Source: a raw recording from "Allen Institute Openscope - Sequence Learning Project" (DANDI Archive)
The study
Head-fixed mice on a running wheel passively watch three 2 s greyscale natural movie clips (A, B, C) while two-photon microscopy images four visual cortical areas at two depths each. Random-order sessions come before and after training sessions with a fixed A-B-C order. The study asks whether cortical neurons come to predict a learned sequence, and whether this is common to several areas.

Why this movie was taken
It is one of many recordings, not chosen for what it shows, so it may be uneventful. It is an excerpt from 29 min into a training session (repeats 292-302 of 500; one earlier training session) of awake male mouse 690567 (Cux2-CreERT2;Camk2a-tTA;Ai93, GCaMP6f in upper-layer excitatory neurons, brighter when a cell fires). Area PM, 167 µm deep. Left: fluorescence at fixed contrast. Right: dF/F against each pixel's median in this clip, 0% black to +35% white; flickering speckle is noise. 142 frames over 59.32 s (about 0.42 s each, 4 raw frames averaged); 1.21 µm per pixel. Motion-corrected by the authors, cropped, shrunk, smoothed; no bleaching correction. Clips run back to back: C 0.8 s, A 2.8 s, B 4.8 s, and so on every 2 s. Mean running speed is 15-37 cm/s during 9-21 s, 11 cm/s during 21-24 s, at most 3 cm/s before and 0 after.

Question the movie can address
Does fluorescence change during the clip, where, and with any relation to movie clips or running?

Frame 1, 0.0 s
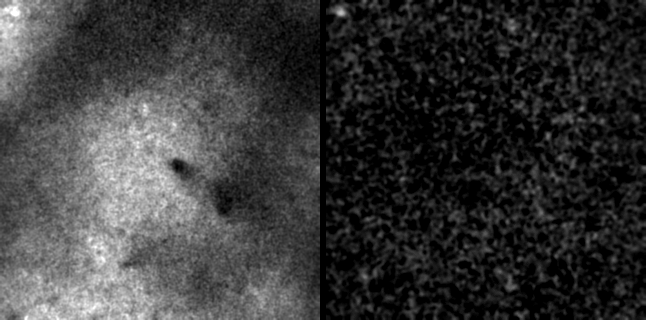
The tissue is layer 2/3 of area PM, a higher visual area, where excitatory neurons receive input from primary visual cortex, neighbouring neurons and brain-state systems. When one of these cells fires, calcium enters through voltage-gated channels and binds GCaMP6f, which brightens within tens to hundreds of milliseconds and fades over several hundred, so averaging to 0.42 s keeps bursts but blurs them. In wide-field imaging of this mouse line most single spikes go undetected [PMC8060029]. In other work, running changes visual cortical activity, and in PM it often lowers activity while a stimulus is shown [PMC8967903]. Here the same three clips repeat in a fixed order, so a cell could follow one image, anticipate the next, or respond mainly to behaviour.

At this moment the end of clip B is on and the mouse is almost still. Most of the labelled tissue is a diffuse glow, probably neuropil (intermingled dendrites and axons) plus out-of-focus light, with few cell bodies resolved. The dark gaps in the middle are probably blood vessels, which lack indicator, and broader dim regions may lie under surface vessels that absorb light. The population is near its baseline: dF/F is mostly noise, apart from one compact spot in the bright tissue at a corner of the field, possibly an active cell or process. A single frame cannot tie it to the clip.

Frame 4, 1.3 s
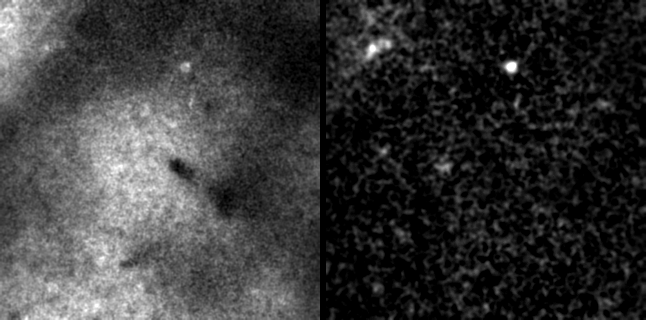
A few scattered neurons fire briefly while most of the population stays near baseline, as expected of the sparse coding reported in layer 2/3. The corner spot fades by 0.8 s, a decay that fits a GCaMP6f transient and supports its being an active cell or process. A cell in the upper dim tissue brightens weakly at 0.4 s, late in B, and is nearly gone by 0.8 s. A compact cell at the opposite end of the field then lights up at 0.8 s and falls to less than half one frame later, so it probably fired one short burst.

Clip C begins at about 0.8 s. By 1.3 s a roughly soma-sized cell beside the dim band has brightened sharply from near baseline, visible even in raw fluorescence, with a faint streak nearby that may be a dendrite. A patch at the edge of the bright corner tissue, already rising at 0.8 s, stays bright, perhaps from neighbouring cells or neuropil.

The mouse is nearly still, so running is an unlikely driver. The timing allows a response to C, but spontaneous firing is equally possible until the cell repeats at later C onsets.

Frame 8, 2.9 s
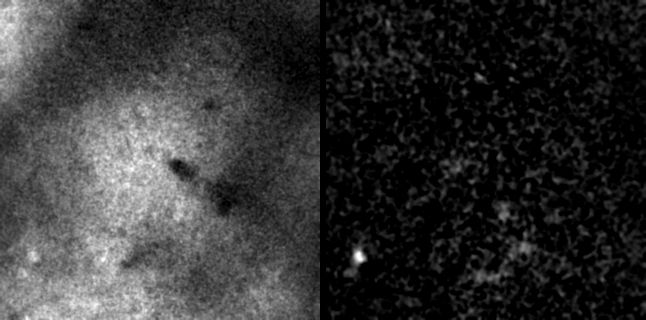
Different neurons take turns firing briefly, so activity stays sparse while its members change. The corner-tissue patch is already fading at 1.7 s, while the cell beside the dim band still shines. Two spots joined by a faint streak near the central vessel flare in that frame, one of them already lit at 1.3 s, perhaps neurites of one neuron.

By 2.1 s the bright cell has lost about nine tenths of its signal in one 0.42 s step. GCaMP6f can fade that fast once spiking stops, and the vessels and tissue texture are unchanged, so nothing shows that the cell left focus. The whole field dims at 2.1 and 2.5 s, including poorly labelled tissue, as screen light reaching the detector would if C's images darken. Bright tissue dims more, so a fall in neuropil activity or slight axial movement may add to it. A second spot near the lost cell and another cell at the lower edge are weakly active in these frames.

On the lower side, another neuron is faint at 2.5 s and strong at 2.9 s. Clip A starts at about 2.8 s, and the 2.5 s frame shows no sign yet of A's light, so firing probably began late in C. A response to C, anticipation of A and spontaneous firing all remain possible. The mouse is still nearly motionless.

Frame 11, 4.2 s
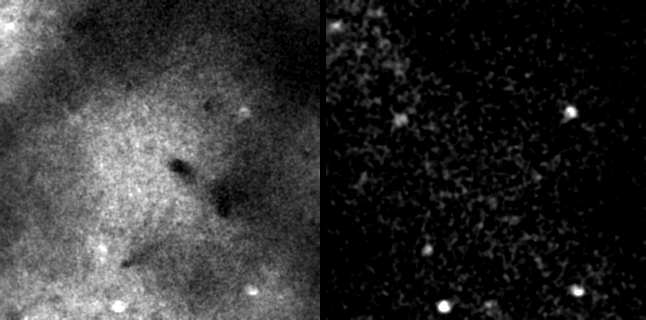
More neurons are now firing together than in any earlier stretch, still a small minority of the tissue. By 3.4 s, about 0.6 s into clip A, at least five compact cells or processes are lit, while the cell active at 2.9 s has nearly faded. Two of them, one beside the small upper vessel and one near the lower bright tissue, brighten further at 3.8 s and weaken by 4.2 s. That course fits a burst lasting several hundred milliseconds, then calcium clearance and unbinding from GCaMP6f.

Others are briefer: a close pair, one with a faint dendrite-like streak, is almost gone by 3.8 s; a cell edging the corner tissue peaks then and is nearly gone a frame later; another near the bottom lights only at 4.2 s. These drops occur while neighbours stay lit, so each cell's own spiking, not a change in the imaging plane, sets when it fades.

The mouse is nearly still, so shared drive from clip A is plausible, but staggered onsets also suit spontaneous activity. Repeats of A must decide.

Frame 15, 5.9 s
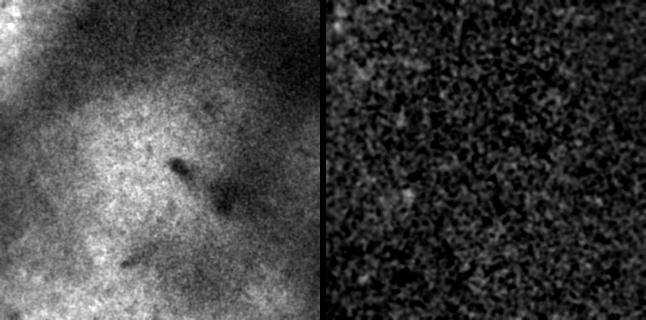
The group of cells active during clip A falls quiet almost in unison, and a smaller, different set takes over. The brightest cells at 4.2 s are nearly dark by 4.6 s, before clip B begins at about 4.8 s, so B cannot have ended their response. Spiking probably stopped and GCaMP6f released its calcium; the two longest-lasting cells had already been weakening since 3.8 s, and the vessels keep their sharpness, so a change of focus is not needed.

Two neighbouring cells or processes near the bottom corner light at 4.6 s; one lasts to 5.0 s. As B begins, a close pair beside the central vessel brightens, then weakens by 5.9 s. Another cell appears at the tissue edge at 5.5 s and is gone by 5.9 s.

From 5.5 s diffuse dF/F rises across the field. The rise is at least as large in the dimmest regions as in bright tissue, the opposite of what neuropil firing or axial motion would give, so light from the screen reaching the detector is the likelier cause. The mouse is nearly still, so running is unlikely.

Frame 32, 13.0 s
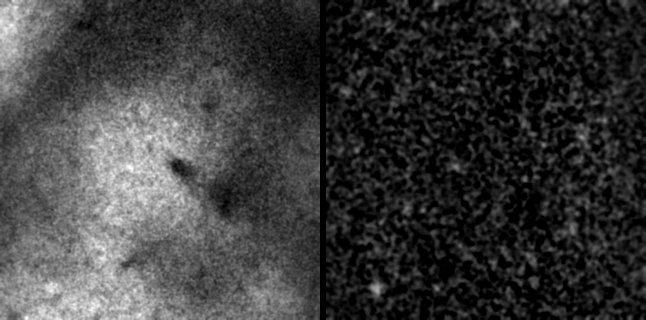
Neurons in layer 2/3 reach their most widespread firing so far, and several repeat what they did in the previous cycle. After a quiet start to clip C, about seven cells light at 7.6 s near and beyond the central vessel and in the lower tissue, with the mouse nearly still. As A begins at 8.8 s a bottom-corner cell fires strongly and the lower-side cell of 2.9 s returns. By 9.3-9.7 s about ten cells are lit. Four of them, near the corner tissue, the small upper vessel and the lower tissue, also fired in the last clip A, which supports drive by A's images.

Running starts near 9 s, so arousal may add to this burst. It does not explain the burst alone: firing had built up during C, and few cells are active from 10.5 s while the mouse runs. One lower cell, dim at 9.3 s, is lit again from late B into C, so it is not responding to A alone. The cell in the upper dim tissue, weakly lit late in the first B, reaches about 50% dF/F at 12.2 s, again late in B.

The diffuse signal falls late in C, is lowest at 10.5-10.9 s, then rises during B, as before. Its strong swing in dim tissue favours screen light over neuropil.

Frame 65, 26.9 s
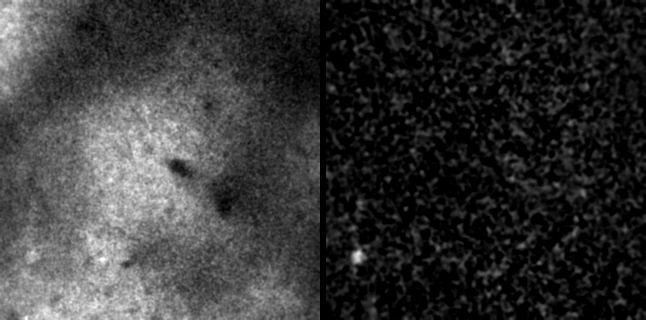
Layer 2/3 now replays similar groups of cells at the same points of the sequence, then falls quiet once the mouse stops. Late in clip C about six cells light together at 14.3 s and again at 20.2 s; one at the tissue edge reaches about 50% dF/F both times. The 20.2 s burst, with about twelve cells, is the broadest so far and comes before A, so slowing did not cause it. After A begins a different group takes over, including the cell beside the small upper vessel at 15.6 and 21.5 s. At 21.9 s that cell has a dark centre, as expected of a soma whose nucleus excludes GCaMP6f. The cell in the upper dim tissue fires late in B at 18.1 and, more weakly, 24.4 s, as it did at 12.2 s. Drive by the images is the simplest reading of such repeats.

Other cells span two clips: the bottom-corner cell fires around both C-to-A and A-to-B at 14.7-17.2 s and 21.0-23.1 s. The cell beyond the central vessel fires early in C at 13.5 s during running and more weakly at 25.2 s at rest, as it did at 7.6 s, but is silent in the C between.

After about 24 s, active cells fall from about five per frame to one or two, probably with falling arousal. At 26.9 s, just into A, only the lower-side cell is bright; while the mouse ran it was silent at 14.8 s and weak at 21.0 s.

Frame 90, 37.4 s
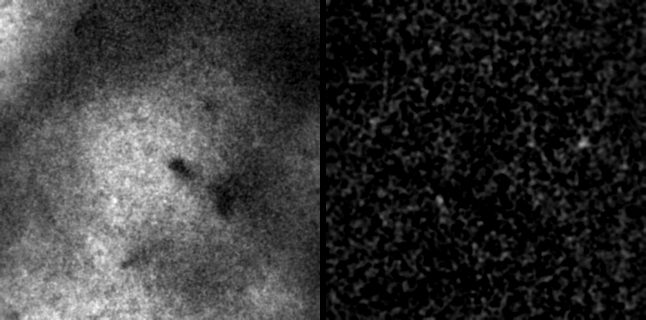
Layer 2/3 neurons fire as a small, changing set with the mouse stationary, about one cell per frame, so running is not needed for this activity although less of it remains. At 33.7 s, in clip A, the cell bordering the corner tissue is very bright and the one near the small upper vessel is weakly active, as in earlier A clips. By 34.5 s both are dark and a lower-tissue neuron that also fired late in A at 22.3 s has taken over. The upper dim-tissue cell fires late in B at 36.2-36.6 s, as it did at 12.2, 18.1 and 24.4 s.

The lower-side cell is lit at both 26.9 and 32.8 s, the same phase as at 2.9 and 8.8 s. It is not evident at 32.4 s and is nearly gone by 33.2 s. Clip A has barely begun at 32.8 s, so late C or anticipation of A probably drives it better than A's images do.

A cell beside the central vessel lights midway through C at 32.0 s, as it did at 1.7, 8.0 and 25.7 s, making it a steadier C follower than the cell beyond the vessel, which is absent in this C and weak at 37.4 s. Diffuse signal drops late in C, A and B, consistent with screen light.

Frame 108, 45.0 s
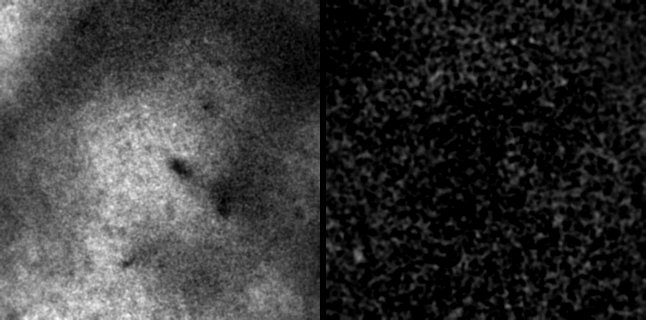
Several layer 2/3 neurons keep their places in the sequence while the rest of the population stays sparse and the mouse remains still. The lower-side cell is very bright at 38.7 s, even in raw fluorescence, gone by 39.5 s, and weakly lit again at 45.0 s. It has now been lit at seven of eight C-to-A changes, missing one during running, so chance is unlikely. At 38.7 s the field still shows the dim light of late C, so the cell began firing before A's images could drive it. Late C images or anticipation of A could do so; the fixed order cannot separate these causes. Its varying strength probably reflects differing spike counts or sampling time.

The cell beside the central vessel fires midway through C at 37.9 and 43.8 s, as in most earlier C clips. The cell beyond the vessel is only weak in both, so it remains the less reliable C candidate. Late in A, at 40.4 s, three cells light together, one a bright soma and one the lower-tissue neuron seen late in A at 34.5 s. Few cells are active midway through A at 40.0 s, so A does not recruit sustained widespread firing every time. Diffuse signal again rises early in B and falls late, fitting screen light.

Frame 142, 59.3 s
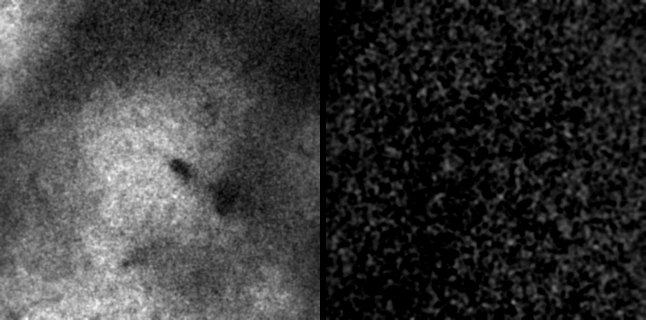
Layer 2/3 stays sparse, and with the mouse still, much of its firing lines up with sequence position. The lower-side cell is at its brightest at 50.9 s, as A begins, and fires again at 56.8 s, when A's light is only starting to appear; it halves by 57.2 s and is gone by 57.6 s. That makes nine of ten C-to-A changes. Its firing starts too early for A's images to be the main cause, leaving late C or anticipation. A brighter neighbour is lit at 57.2 s, its dark centre marking a soma with an indicator-free nucleus.

Other cells take brief turns. One fires late in A at 46.7, 52.6 and 58.5 s, and another just after B begins at 47.1, 53.0 and 58.9 s: two cells in the same order in three successive cycles. The corner-tissue cell fires in A at 51.7 and 57.6 s. The cell beside the central vessel fires during C at 49.6 and 56.0 s, and the candidate beyond it at 55.5 s. By 59.3 s the B-onset cell is fading and none is clearly active.

Diffuse signal is high early in B and C but only for the first half second of A, again suggesting screen light. The fixed order leaves learned prediction and ordinary visual responses unseparated.

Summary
Layer 2/3 excitatory neurons in PM combine visual, recurrent and brain-state inputs; spikes admit calcium, which brightens GCaMP6f. Through the minute, small groups of cells fired bursts lasting about 0.4-1.5 s while most tissue stayed near baseline. About four to five cells were active per frame until 24 s, but only one to two after the mouse stopped.

The bursts were ordered. Of 38 cells active at least three times, 24 recurred at a consistent point of the 6 s cycle (p < 0.01 against shuffled timing). Distinct cells marked the middle and end of C, the C-to-A change, early, middle and late A, the start of B and late B. In the bottom corner, one cell fired strongly near 9, 15, 17, 21 and 23 s and was silent after about 24 s. A lower-side cell lit at nine of ten C-to-A changes. Diffuse signal rose and fell with the clips, at least as strongly in dim tissue, and was flat on grey screens in a same-mouse recording, which fits screen light.

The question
Yes. Fluorescence changes in scattered cells rather than across the tissue. Clips: timing relative to the clips is clear for many cells. In a random-order recording of this mouse four days later, a late-C cell followed all 11 C clips, a late-B cell all 6 B clips and a late-A cell all 7 A clips, whatever came before, including grey. Those three therefore respond to clip content without needing the fixed order. Running: activity is higher before and during the run than after it. It was already high at no more than 3 cm/s, so arousal rather than running itself may matter, and one bout cannot show cause. Prediction cannot be tested within this clip.

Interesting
1. The lower-side cell marks the C-to-A change and at least twice was lit before A's light appeared. It did so at seven of ten changes in a still recording the next day, but never in the random-order recording, even at three C-to-A changes. Anticipation learned in the fixed order would fit, but the mouse ran throughout that recording. Moderate confidence in the locking, low in its cause. Test: random-order trials at rest, and omission of A.

2. Two cells about 24 µm apart may depend on behaviour in opposite ways. The bottom-corner cell was strong during running and silent afterwards; the lower-side cell was weak or absent at the two changes in mid-run and reliable at rest. In the same-mouse recordings the corner cell was strong with running and weaker at rest, again the reverse of its neighbour. Low to moderate confidence. Test: compare many running and still repeats, with pupil size measured.

3. Activity fell about fourfold when the mouse stopped, whereas in other work running in PM often goes with lower activity during stimuli [PMC8967903]. Baseline fell only about 2% and late transients stayed bright, so bleaching is an unlikely cause. Low confidence: one bout, though this mouse's all-running recording had more transients (2.8 per frame) than its all-still one (1.8). Test: relate activity to pupil and speed across the session.

